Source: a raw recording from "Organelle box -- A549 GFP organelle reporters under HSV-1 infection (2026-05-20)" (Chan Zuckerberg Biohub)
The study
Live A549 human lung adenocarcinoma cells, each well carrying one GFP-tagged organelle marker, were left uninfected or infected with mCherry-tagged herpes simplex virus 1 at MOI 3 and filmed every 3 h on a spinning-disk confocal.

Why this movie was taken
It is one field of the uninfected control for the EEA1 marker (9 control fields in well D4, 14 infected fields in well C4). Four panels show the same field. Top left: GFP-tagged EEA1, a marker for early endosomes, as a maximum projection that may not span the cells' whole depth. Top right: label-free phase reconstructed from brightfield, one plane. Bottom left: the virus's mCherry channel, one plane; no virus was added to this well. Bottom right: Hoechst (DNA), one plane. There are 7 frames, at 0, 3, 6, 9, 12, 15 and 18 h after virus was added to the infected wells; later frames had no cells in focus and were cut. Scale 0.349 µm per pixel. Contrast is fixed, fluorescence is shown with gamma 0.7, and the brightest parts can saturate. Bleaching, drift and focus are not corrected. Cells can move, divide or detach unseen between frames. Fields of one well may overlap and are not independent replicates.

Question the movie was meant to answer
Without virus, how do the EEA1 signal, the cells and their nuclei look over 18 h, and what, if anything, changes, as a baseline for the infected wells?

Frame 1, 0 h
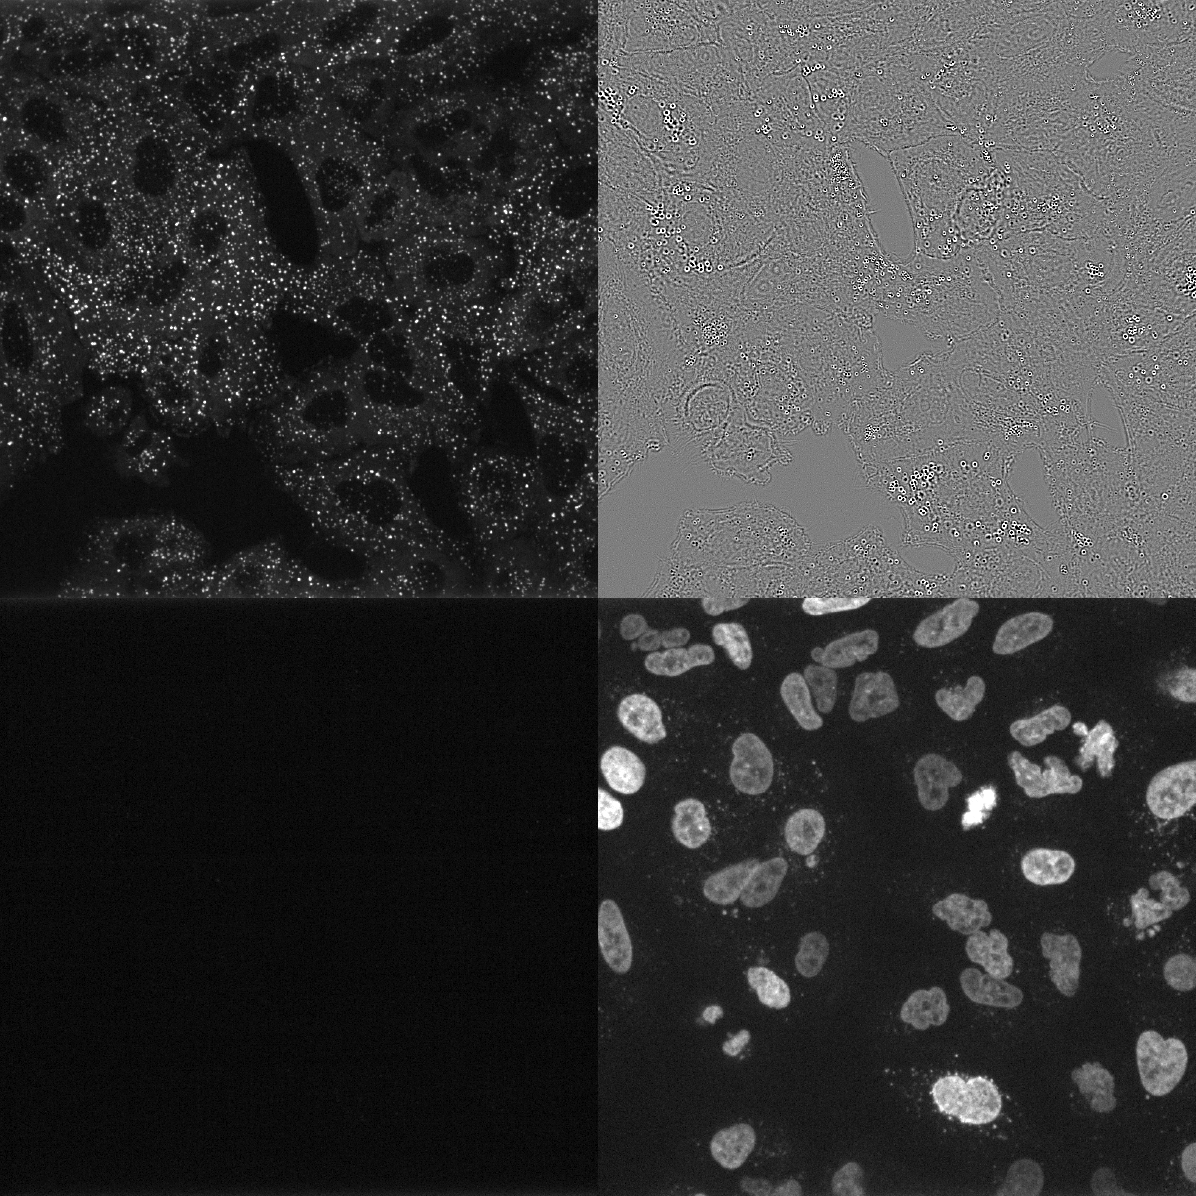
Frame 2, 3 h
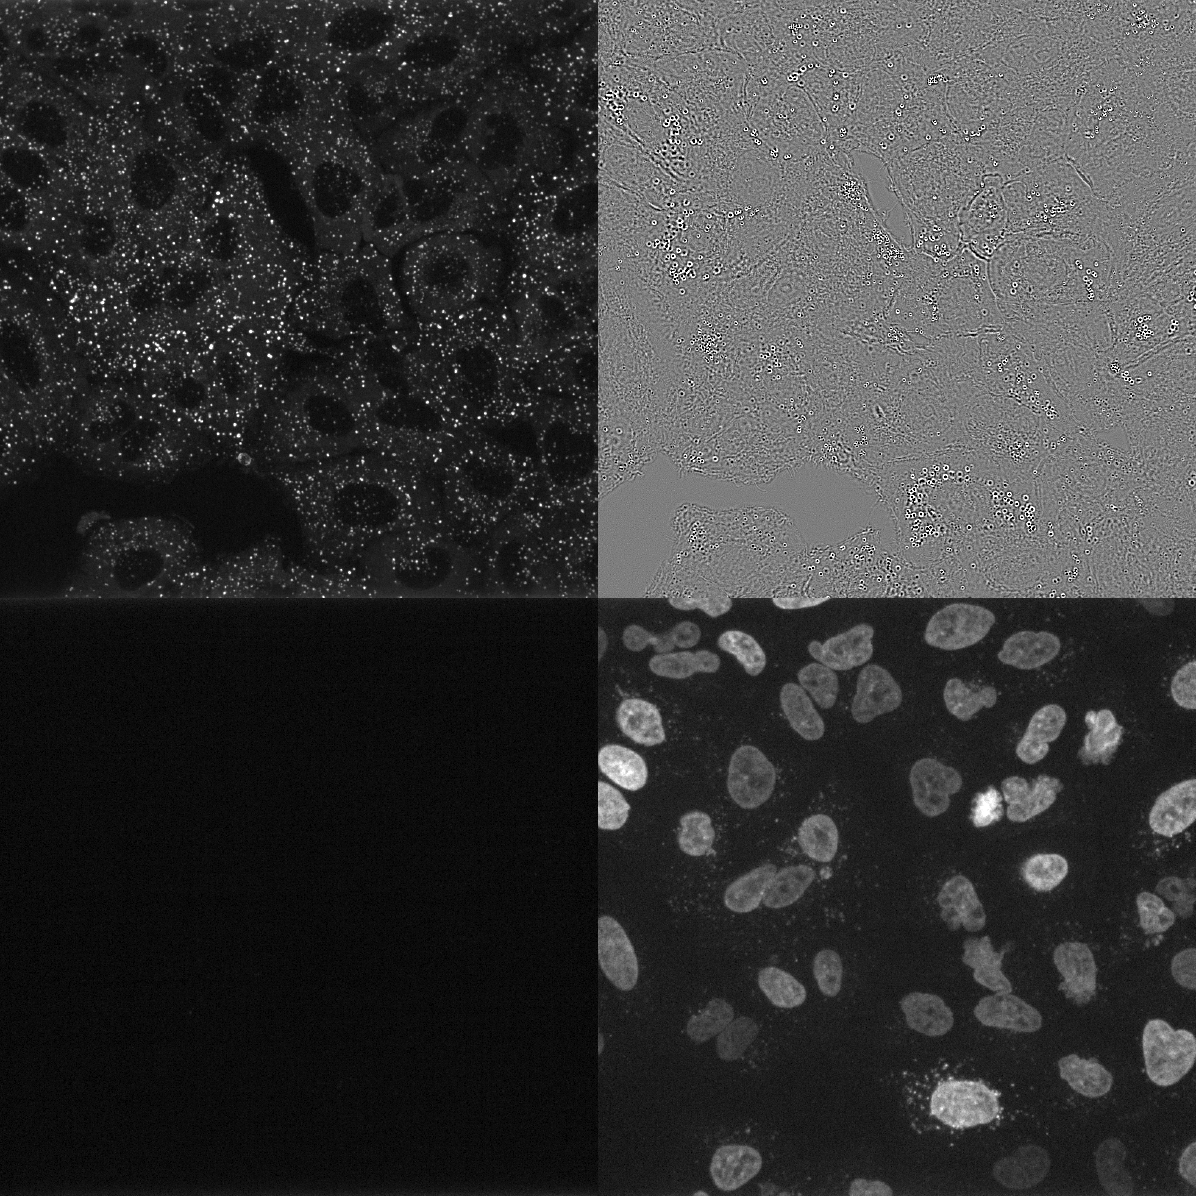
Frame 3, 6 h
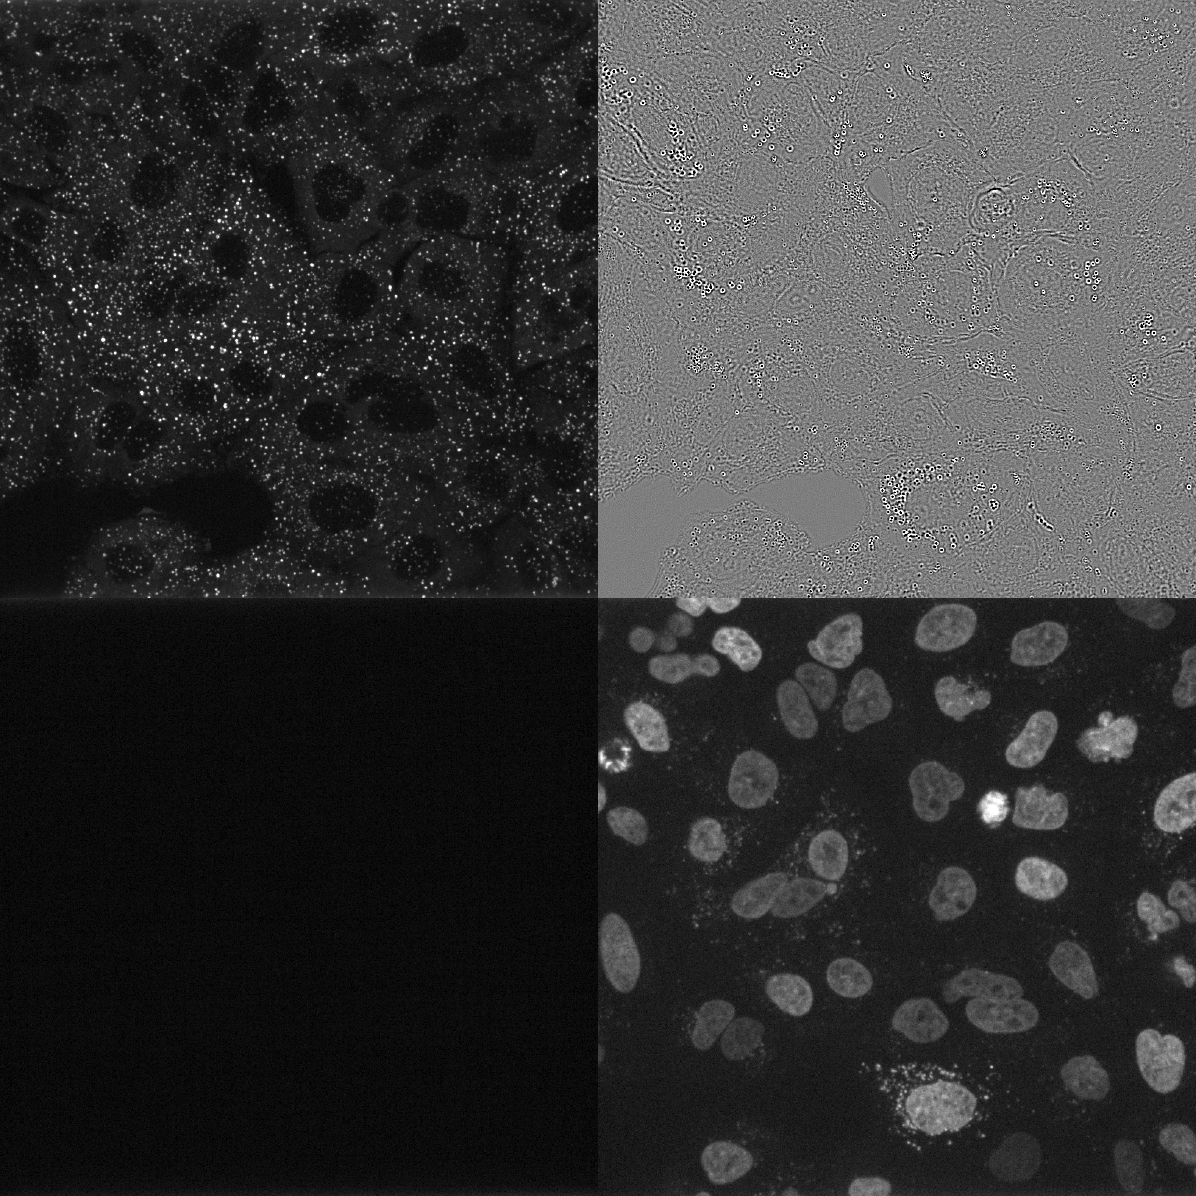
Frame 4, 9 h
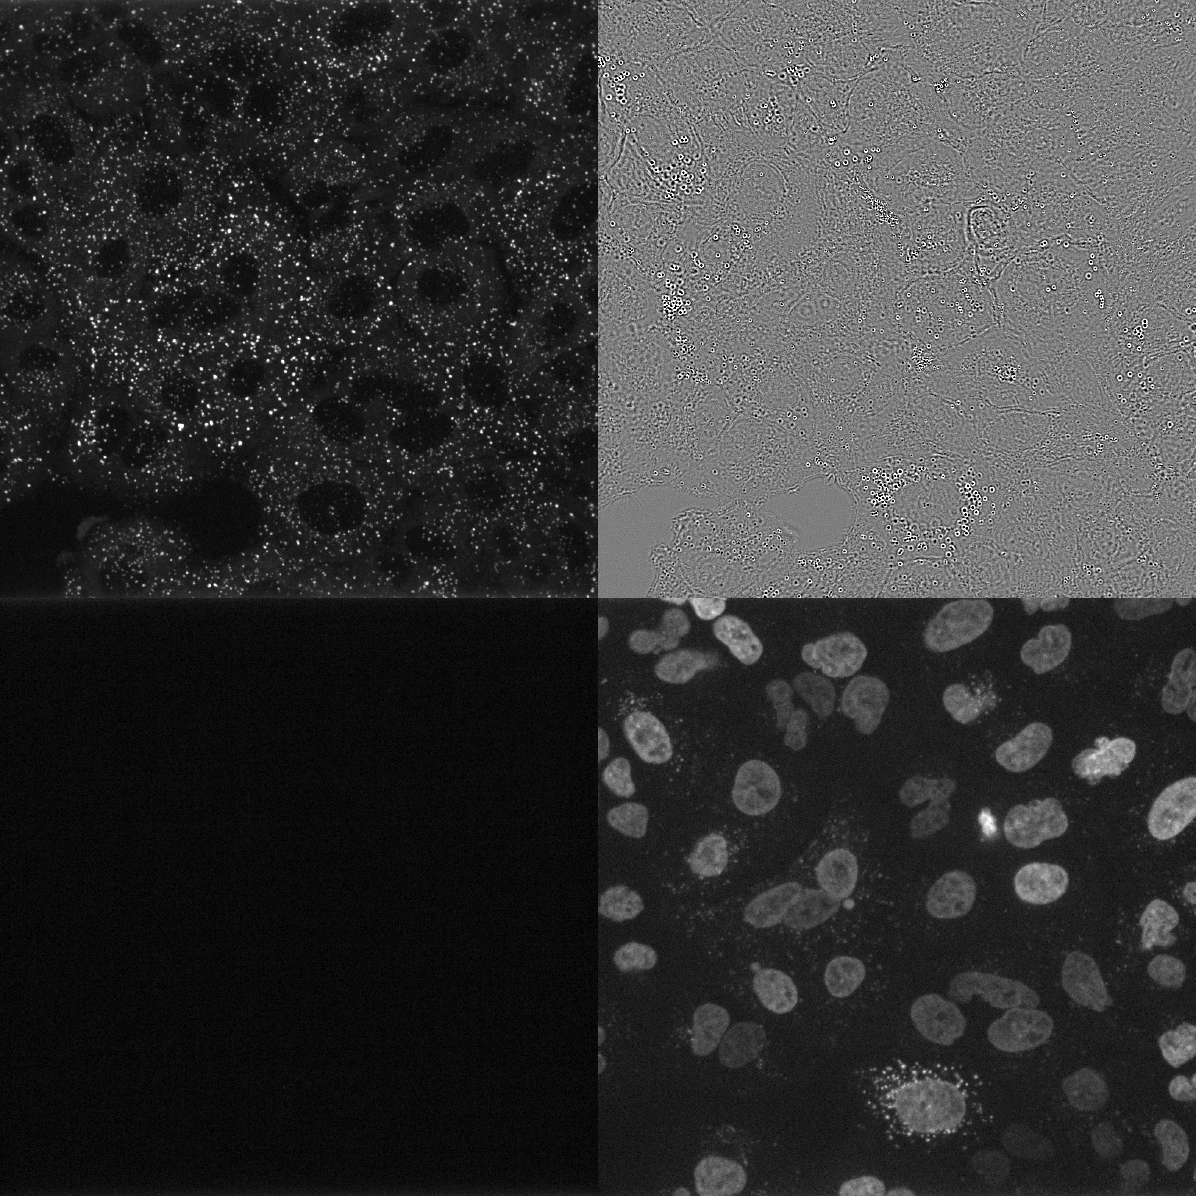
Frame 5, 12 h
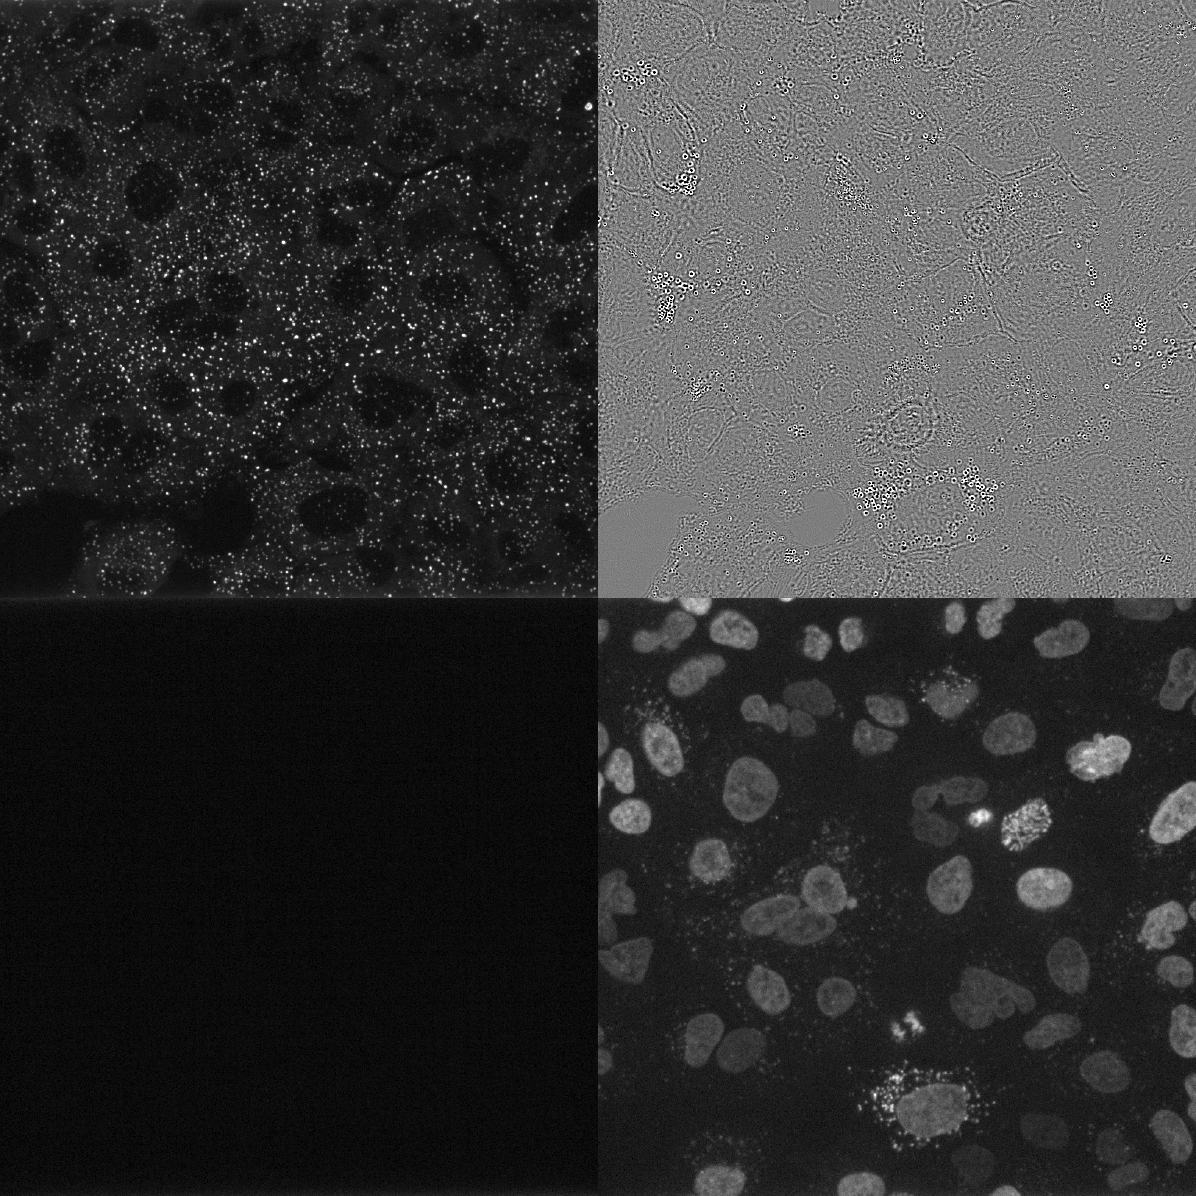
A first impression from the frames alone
Hoechst specks build up in a few cells while nuclear Hoechst falls. Seen: discrete Hoechst-positive specks gather around certain nuclei and become more obvious with time, while nuclear signal drops by about 40% overall. Neighbouring cells show few or none. The specks do not match EEA1 puncta, and one speck-bearing cell appears to pass specks to both daughters by 18 h. Known: Hoechst is a weak base and a substrate of the ABCG2 exporter, and A549 cultures contain Hoechst-exporting side-population cells. Inference: these cells may move dye from the nucleus into acidic vesicles or lamellar-body-like organelles, so the specks could mark a cell state (lysosome-rich, senescent or alveolar type II-like). Mitochondrial nucleoids or mycoplasma are alternatives. It matters for the infected wells, where cytoplasmic Hoechst specks could be mistaken for viral DNA.

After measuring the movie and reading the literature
Some cells gather Hoechst-channel specks outside the nucleus
In uninfected lung cancer cells stained with the DNA dye Hoechst, one of six measured cells clearly gained bright specks around its nucleus over 18 h while nuclei generally faded, but what the specks are and whether they take dye from the nucleus is untested.

What cannot be settled comes first: without a dye-free well, a lysosome marker, an inhibitor or a mycoplasma test, the specks' identity and any transfer of dye remain untested.

What is seen: all four control fields contain cells with bright Hoechst-channel dots crowded around the nucleus. Build-up is clear in 1 of 6 measured cells, the droplet-rich one: 36 to 80 specks, contrast up 2.6-fold, nuclear signal down 61%, with a dip at 12 h. Two more cells appear to gain specks by eye. It is not a general trend per cell: the share of speck-rich cells rises in two fields and falls in two, although bright specks in total rise in all four as cells multiply.

Nuclear fading is general: 47% here, 13-30% in the other controls. A nearly speck-free nucleus lost a third, and net speck gain is only 2.5% of nuclear loss over 602 pairs. Bleaching, dye loss and sharing at division suffice (inference). Yet high-speck cells lost slightly more in 7 of 7 intervals, so a small transfer is not excluded. Speck-rich cells are not consistently dim, which counts against simple dye exporters.

The specks carry weak mCherry-channel signal without virus. After correction for camera pattern it holds for dim specks in 4 of 4 fields; for bright ones it is clear in two, modest in one and within error in one. Brighter nuclei show about none. Dye in acidic or lipid-rich organelles and autofluorescent lysosomal material both fit. Overlap with EEA1 is small but not zero, and specks sit near, mostly not on, refractile droplets.

Could processing produce this? Hoechst is one plane, so height changes can alter speck counts and nuclear totals; this may explain part of the rise and the 12-15 h reversals. GFP is a projection, so EEA1 overlap can be accidental or missed. The red signal is below one grey level and emerges only on averaging 190-2193 sightings of reduced, gamma-coded images. None of these creates the bright specks themselves.

Inheritance by daughters: 0 of 2 candidates confirmed.

No source paper exists and the record is silent. The nearest paper opened, PMC3025911, already shows Hoechst concentrated in ABCG2-rich vesicles between cells; what remains is a descriptive case in A549 reporter cells. Similar specks appear at 0 h in 2 of 2 infected fields opened, so cytoplasmic Hoechst dots there are not by themselves evidence of viral DNA.

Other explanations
(1) Autofluorescent lipofuscin-like lysosomal contents, about 25%. For: second-channel signal that scales weakly with Hoechst (ratio 0.016 dim, 0.006 bright, a check, dim inflated by camera pattern); GFP-channel excess at bright specks in 4 of 4 fields (1.8-3.1). Against: 2.6-fold contrast gain in 18 h in one cell, no rising mCherry trend. Test needed: dye-free well. (2) Mitochondrial nucleoids, about 10%, more for faint halos. For: dots in most cells. Against: bright clustered dots in few cells, red signal. Test needed: mitochondrial marker. (3) Mycoplasma or debris, about 5%. Against: inequality between cells, perinuclear. Test needed: PCR. (4) ABCG2-driven transfer to vesicles, about 10%. For: A549 ABCG2 heterogeneity in print; slightly greater nuclear loss in high-speck cells, 7 of 7 intervals. Against: speck signal against nuclear brightness, rho -0.16 to 0.56 over 31 field-frames, not the clear negative expected of exporters; the speck-richest cell started bright. Test needed: inhibitor. (5) Imaging artefact: unlikely for bright specks; height or focus may explain part of the change.

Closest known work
Nearest opened: PMC3025911 (passages). ABCG2-rich vesicles between resistant breast cancer cells concentrate Hoechst 33342, blocked by an ABCG2 inhibitor; such vesicles are also stated for A549/K1.5. Same: Hoechst in vesicles. Different: cell-cell contact vesicles in resistant lines. Left as new: an untested description of many small perinuclear Hoechst-channel dots in A549 reporter cells, clearly rising in one measured cell, with weak red-channel signal. PMC5113006 (opened, passages): dynamic ABCG2-dependent Hoechst populations in A549 by flow cytometry; no specks in passages returned. PMC6143240 (opened, passages): DNA dyes including DAPI label mitochondrial nucleoids in live cells. PMC11468280 (opened, one passage): long live imaging with Hoechst; nothing on vesicles returned. Abstracts only: PMC7674423 (protonatable Hoechst forms with different emission), PMC6756094 (palbociclib trapped in acidic vesicles), PMC7290590 (weak bases in lysosomal membranes), PMC6952905 (Hoechst/DAPI and mycoplasma).

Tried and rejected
First segmentation swallowed specks into the droplet cell's mask (area to 5056-5289 px) and lost the rise; replaced before a check. The other five tracks were not remeasured, and a seventh track's printout was cut off. Last point of the bright-nucleus track (area falls to 872 px) and late points of the upper-left track were discarded as lost. Specks as refractile droplets: not supported in one cell by overlay and dark-centre score, but there was no positive control for that score, and phase texture at bright specks is above its local null in 4 of 4 fields (by 1.7-6.0), so they lie near such structures and partial overlap is not excluded. Specks as EEA1 endosomes: mostly not supported, but GFP contrast is positive in 4 of 4 fields and fraction near puncta is high at 9 h (0.30 against 0.17). Camera pattern exists (about -0.05 at negative peaks in both same and other frames) and does not explain the mCherry signal overall, but leaves bright specks in D4_3 within error. Ten searches of open titles and abstracts found no identical report.

